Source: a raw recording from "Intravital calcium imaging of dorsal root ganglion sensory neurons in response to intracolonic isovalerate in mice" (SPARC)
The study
The authors image the exposed L6 dorsal root ganglion of live, isoflurane-anaesthetised NaV1.8-GCaMP6s mice, with the spine stabilised. They test whether isovalerate (200 μM), given into the colon through a rectal catheter, changes sensory neuron activity, and whether serotonergic signalling is involved. A separate group receives alosetron, a 5-HT3 receptor antagonist, 10 minutes before isovalerate.

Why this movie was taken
It is one of many recordings, from males and females, with isovalerate alone or after alosetron. This one is male mouse JCAN-11-7a, alosetron plus isovalerate group; Image3 and Image5 of the same mouse are separate files. Single confocal view; grey is GCaMP6s in NaV1.8 neurons, brighter when calcium rises. 495 frames over about 502 s, about 1 frame per second; 1.66 µm per pixel, so the field is about 850 µm wide. Lightly smoothed, gamma 0.7, one contrast for the whole movie, so brightness cannot be compared between movies. Movement is not corrected. The enema time and the protocol step covered (baseline, alosetron or isovalerate) are not recorded. The recording was not chosen for what it shows and may be uneventful.

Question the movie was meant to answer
Does the calcium signal of individual ganglion neurons change during the recording, in which cells, when, and for how long?

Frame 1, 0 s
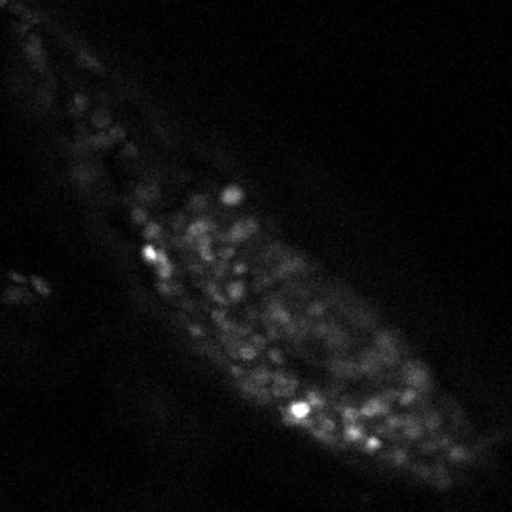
The L6 dorsal root ganglion holds the cell bodies of sensory neurons that link pelvic organs, including the distal colon, and somatic tissues to the sacral end of the spinal cord. NaV1.8 restricts GCaMP6s largely to nociceptors and related small and medium neurons. When a peripheral ending fires, spikes can invade the soma, open voltage-gated calcium channels and brighten the reporter, which then fades over seconds as calcium is pumped out. In the gut, isovalerate, a bacterial metabolite, is known from other work to stimulate enterochromaffin cells, whose serotonin excites afferent endings through 5-HT3 channels. Alosetron should block that step, though only a small fraction of these somata probably serve the colon.

At the start, most neurons appear to be at rest: dozens of round somata, packed along the tapering ganglion, show only dim resting fluorescence, and some are paler at the centre, as expected when the sensor is excluded from the nucleus. A few cells along one margin are far brighter, notably one toward the broad end and one near the narrower part. They may be firing, carry high resting calcium, express more sensor or be damaged; a single frame cannot separate these. Blurred cells probably lie deeper.

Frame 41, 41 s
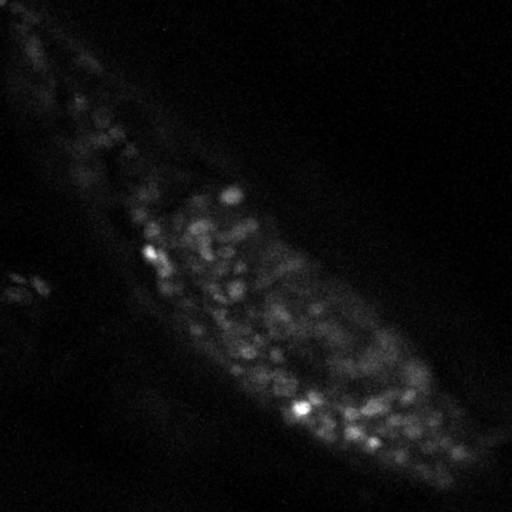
At least two neurons fire while most of the ganglion stays quiet. A soma touching the bright broad-end neuron on its outer side brightens sharply at about 11, 15 and 22 s, roughly doubling at 15 s, and a small soma about 80 µm nearer the broad tip rises by about 40% at 23 s. Each GCaMP6s rise takes a second or two, fades within seconds and stays inside one soma, as expected of short spike trains. There is no synchronous volley. Sparse spontaneous firing is plausible: about 4% of ganglion neurons showed transients under ketamine-xylazine in other work [PMC6625980].

The two brightest marginal neurons stay bright for longer than one brief burst should last, so tonic firing, chronically high calcium, strong sensor expression or injury remain possible.

One small soma in the middle of the narrower half dims by about 40% between 7 and 20 s and stays dimmer. It could be clearing calcium from earlier activity. Another marginal soma, just narrower-ward of the bright broad-end neuron, halves over the same seconds, so a slight shift in focal depth remains possible.

Sparse firing here cannot be credited to alosetron, because the stimulus timing is unknown.

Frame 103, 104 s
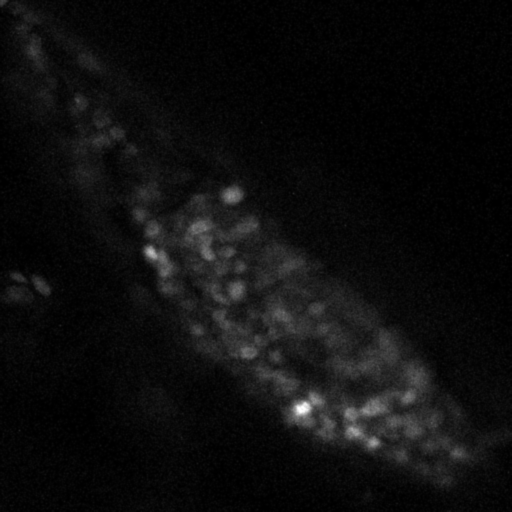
Scattered neurons fire singly through this interval, with no coordinated activation. Two small somata, one in the body between the bright marginal cells and a dimmer, probably deeper one near the ganglion's centre, brighten at 42 to 43 s by about half and about double. The soma on the outer side of the bright broad-end neuron repeats bursts at 44, 47 and 52 s, and other single cells rise at about 59, 73, 77, 79 and 101 s. Each fades within seconds while its surroundings barely change, which fits short spike trains.

The small soma that dimmed in the narrower half rebrightens by about 40% around 66 s and fades again over some 10 s. Its neighbours stay level, so slow calcium changes in that cell now look more likely than drift.

The bright broad-end neuron loses about a quarter of its core signal by 80 s and partly regains it by 104 s, and the bright neuron near the narrower part falls by about 30%. Other somata on the outer margin also dim, so slow tilt or depth drift of the living ganglion may share in these changes.

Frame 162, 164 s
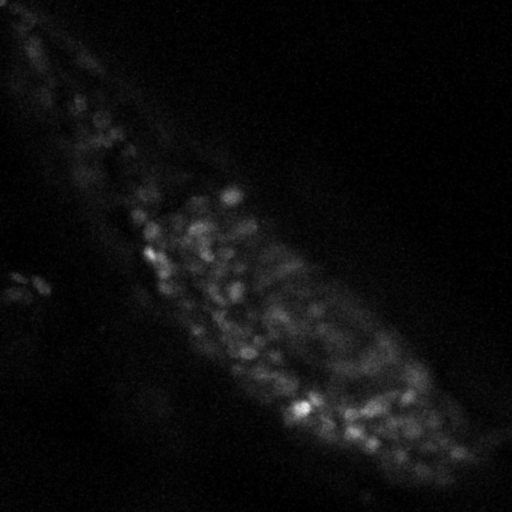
One neuron fires a clear brief burst in this interval. A soma near the margin opposite the bright cells, about midway along the ganglion body, jumps to about two and a half times its resting GCaMP6s signal between 141 and 142 s, loses half of that rise within about 4 s and is back near rest by 151 s. Its immediate neighbours do not brighten with it. A rise this fast, cleared within about 10 s, fits calcium entry during a short spike train, followed by extrusion and uptake into stores. A depth shift is unlikely, because it should have altered nearby cells too.

Other cells also fire singly: the small soma between the two bright marginal neurons again at 109 s, a dim cell just outside the broad-end margin at 116 s, and the soma on the outer side of the bright broad-end neuron at 133 s. The bright broad-end neuron remains bright, though below its starting level.

These isolated transients could be spontaneous or evoked from any tissue this ganglion serves. With the stimulus time unknown, they cannot be tied to the colon, isovalerate or incomplete 5-HT3 block.

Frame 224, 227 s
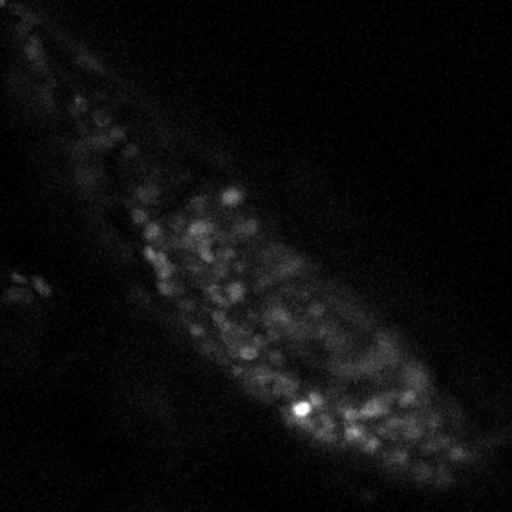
The bright neuron near the broad end regains the level it had at the start. Its core GCaMP6s signal, about 70% of that level at 174 s, climbs to near the top of the brightness range between about 176 and 190 s and holds there to 227 s. The soma touching its outer side bursts at 187 to 190 s during this climb, and again at 214 s, so renewed firing in both cells is possible. Somata on the inner side change little, but outermost-margin cells brighten in sequence from about 150 s, so tissue drift carrying the margin back into focus could produce much of the rise. High sensor expression alone would not explain it without such drift.

The bright neuron near the narrower part keeps fading: it has lost about two-thirds of its first brightness but is still brighter than the soma touching it, which has lost only about 15%. That contrast favours falling calcium in this cell over drift.

Two other neurons fire briefly and alone, the small soma between the bright marginal cells at 170 s and one in the narrower half at 213 s. This is not a ganglion-wide response, and its trigger remains unknown.

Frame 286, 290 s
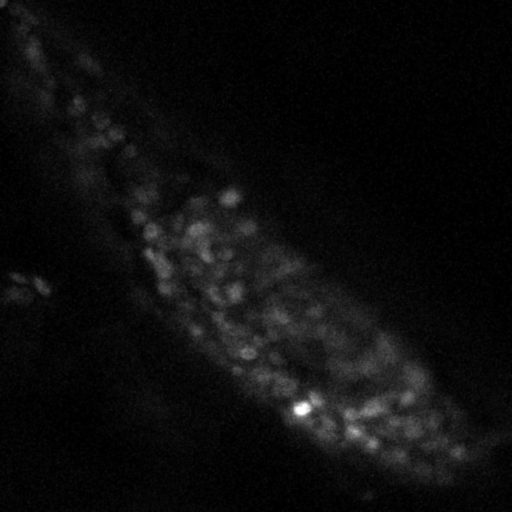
Several neurons fire brief single bursts between 227 and 290 s, with no shared volley. The dim cell just outside the broad-end margin fires again, its GCaMP6s signal rising more than fourfold near 282 s. A cell at the opposite edge doubles at 260 s after weaker rises in the preceding 25 s. The soma on the outer side of the bright neuron bursts at 238 s, and small cells rise at about 229 and 266 s. Each recovers within seconds.

The bright broad-end neuron holds its high signal, now for about 95 s, easing only slightly. GCaMP6s would have faded within seconds of a single burst, so calcium entry must be continuing, clearance must be impaired, or resting signal must be high. Its soma looks filled to the centre, whereas a dimmer neuron along the same margin keeps a pale centre, consistent with a sensor-free nucleus. In cultured cortical neurons, nuclear filling accompanies GCaMP overexpression and damage [PMC5904127], so poor health gains some weight here. However, near-saturated brightness could hide both a pale nucleus and firing-related fluctuations, so tonic firing remains possible.

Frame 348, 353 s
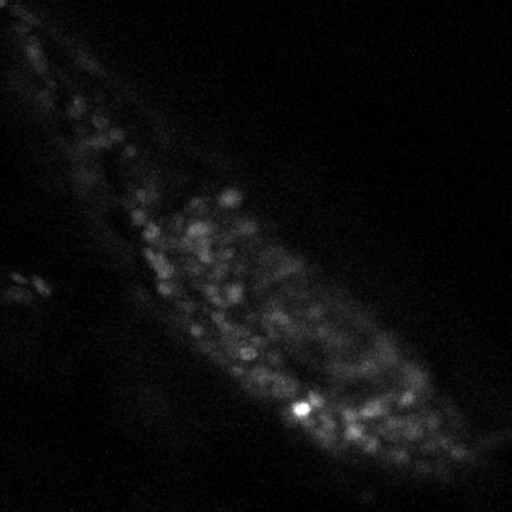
The largest burst so far comes from a neuron inside the broad end, about 100 µm from the persistently bright cell. Its GCaMP6s signal starts up at 302 s, more than doubles by 305 s and is nearly back by 312 s, while most somata beside it stay level. A quick rise with a decay of several seconds fits a short, strong spike train.

The small neuron touching the inner side of the bright cell also fires, rising by about two-thirds in two close peaks at 331 and 334 s and recovering by about 342 s. Its bright partner does not brighten then, so spilled light is an unlikely cause. Communication between neighbouring somata through glia is known in injured or inflamed ganglia [PMC4602093], but one event beside a near-saturated cell cannot test it.

Other single cells fire too: the soma on the bright cell's outer side at 301, 325 and 341 s, the deep central soma at 322 and 347 s, and one next to the pale-centred neuron at 320 and 340 s. Two broad-end cells give small rises near 335 s. Firing is more frequent but still scattered.

The bright neuron keeps its high signal, now for nearly 160 s, dipping modestly near 310 s. Another marginal soma nearer the broad tip keeps dimming, through falling calcium or drift.

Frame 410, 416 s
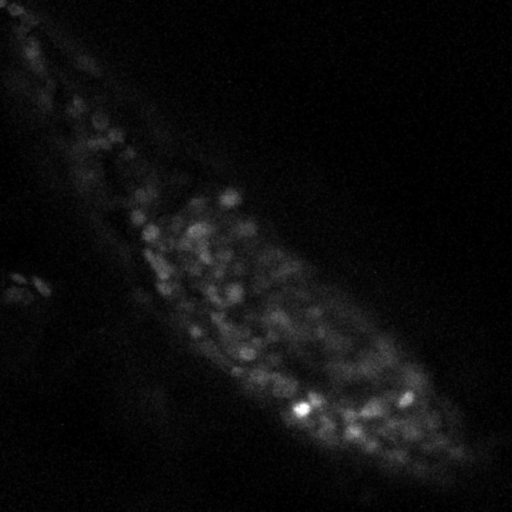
A neuron near the broad end, on the side opposite the persistently bright cell, fires two bursts in quick succession at the end of this interval. After a small GCaMP6s rise at 374 s it starts up at 407 s, peaks about 50% above rest at 409 to 410 s, falls about halfway or more by 413 s, and climbs again to a higher level by 416 s, while the somata beside it do not brighten. Calcium entry during two spike trains explains changes this local and this quick; refocusing does not.

Other cells fire around it. The dim cell outside the broad-end margin and the small soma between the bright marginal positions both burst at about 410 s, and a cell at the extreme narrow end rises from 411 to 415 s. Earlier, the pale-centred neuron and one near the bright cell both rise around 394 s, and a broad-end soma at 364 s. With this many scattered bursts, a few near-coincidences are expected by chance, so they need not mean shared input.

The persistently bright neuron has stayed high for about 220 s, its core slightly dimmer. At the broad tip, two adjacent outer somata brighten slowly and fade between about 360 and 415 s while others dim, probably through tissue drift.

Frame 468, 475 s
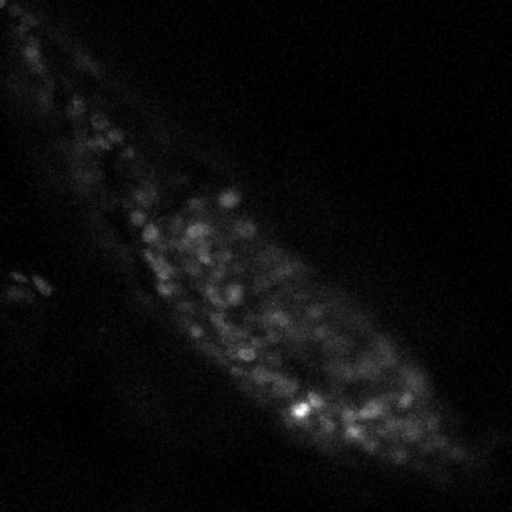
The neuron opposite the persistently bright cell ends its second burst: its GCaMP6s signal peaks at 417 s at about twice its resting level, loses half that rise by about 420 s and is back near rest by 425 s, where it stays through 475 s. With the adjacent somata nearly unchanged, this fits a short spike train whose calcium is promptly extruded and taken up into stores. The cell does not fire detectably again.

Other neurons continue to fire alone. The soma on the outer side of the bright cell bursts at 424, 431 and 446 s, a central soma at 434 s, the one beside the pale-centred neuron at 438 s, another in the body at 444 s, and the deep central soma and a cell in the narrow part both near 464 s. Activity is therefore spread across scattered single cells of unknown target.

The persistently bright neuron stays far above its neighbours, now for about 280 s, but its core weakens by about a tenth after 445 s. Its calcium may be starting to fall, although outer-margin cells dim over the same seconds, so drift could do the same. The contrast with quickly recovering cells still points to continuing calcium entry, impaired clearance or a high resting signal.

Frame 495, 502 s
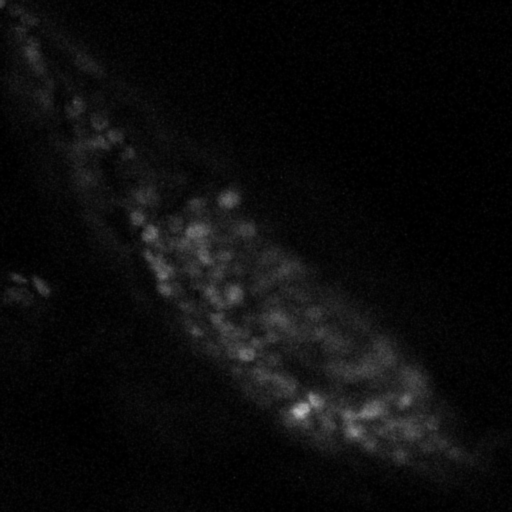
The persistently bright neuron probably begins to lose calcium as the recording ends. Its core GCaMP6s signal drops by about a fifth between 475 and 480 s, recovers slightly near 484 s and falls to roughly two-thirds of its 475 s level by 501 s, though it is still the highest in the ganglion. This uneven decline could reflect slower firing or recovering clearance, and it makes a permanently fixed, dying state a little less likely. The neuron touching its inner side stays level, which favours a change in this cell, but another soma nearby dims by about a tenth and a small marginal soma nearer the narrow end also fades, so tissue drift may explain part of the fall.

One small neuron, beside the pale-centred cell, fires again at 481 s, rising by about 70% and recovering within seconds.

Over the whole movie about 25 neurons make at least 50 such brief transients, some repeatedly, and a few cells change slowly. Their timing is scattered rather than shared, so there is no ganglion-wide response, but without stimulus timing or identified colonic neurons this cannot show whether isovalerate acted or alosetron blocked it.

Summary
The L6 ganglion houses sensory somata serving pelvic organs and somatic tissues. In NaV1.8 neurons, spikes reaching the soma should open calcium channels and brighten GCaMP6s, which fades as calcium is cleared. Most neurons stayed dim and steady, but about 25 fired at least 50 brief transients from beginning to end. Each rose within a few seconds, cleared in roughly 5 to 15 s and stayed inside one soma.

The largest came from a broad-end neuron at 305 s, which more than doubled. Others include a cell opposite the bright margin at 142 s, a neuron touching the brightest cell at 331 to 334 s, and a broad-end neuron with two bursts at 409 and 417 s. Several cells fired repeatedly. The most active touches the outer side of the brightest neuron and burst more than a dozen times.

The brightest broad-end neuron began near the top of the brightness range, dimmed between about 60 and 175 s, returned to its first level by 190 s, stayed high and weakened after about 475 s. Parallel changes in outer-margin cells implicate slow tissue drift, at least in part. A second bright marginal neuron faded smoothly to its neighbours' level by about 300 s. The ganglion never responded as a whole.

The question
The movie answers this well for brief events. Individual neurons do change their calcium, for seconds at a time, throughout the recording. Their fast rise, slower decay and steady surroundings exclude focus shifts as the general explanation, and almost no opposite, downward events occur. Their timing is no more clustered than chance. In another recording of this ganglion (Image3), at least a dozen cells fire within about 33 frames, so a recruited response is detectable here and this movie lacks one. A recording from another mouse given isovalerate without alosetron also shows scattered transients, at a similar rate.

Slow changes are less certain: near saturation the brightest cell's true amplitude is hidden, and drift affects the outer margin. Percentage rises are approximate, because the display processing is not fully known. Without stimulus times or identified colonic neurons, no change can be attributed to isovalerate or alosetron.

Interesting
1. One neuron kept a high signal for minutes, apparently filled to its centre, then dimmed. It may fire tonically, express much sensor or be injured but partly recovering. I am fairly sure of the high signal, not its cause. Lower-gain imaging with electrical recording would reveal firing, and a nuclear marker and an injury marker such as ATF3 would test cell health.

2. The bright marginal neuron near the narrower part lost about 85% of its signal, with a time constant near 170 s, while the soma touching it lost only about 15%. Calcium may be recovering after discharge triggered by surgical exposure. Confidence that the fall belongs to this cell is moderate; confidence in the cause is low. Repeated z-stacks with a calcium-insensitive fluorophore, from exposure onward, would test both.

3. Two neurons touching the persistently bright cell fire: one repeatedly, the other mainly near 331 s. Coupling through satellite glia is possible, since glial coupling rises after colonic injury or inflammation [PMC4602093], but confidence is very low: the bright partner is near saturation and no matching rise was resolved at 331 s. Stimulating one cell while imaging both, before and after gap-junction block, would test it.

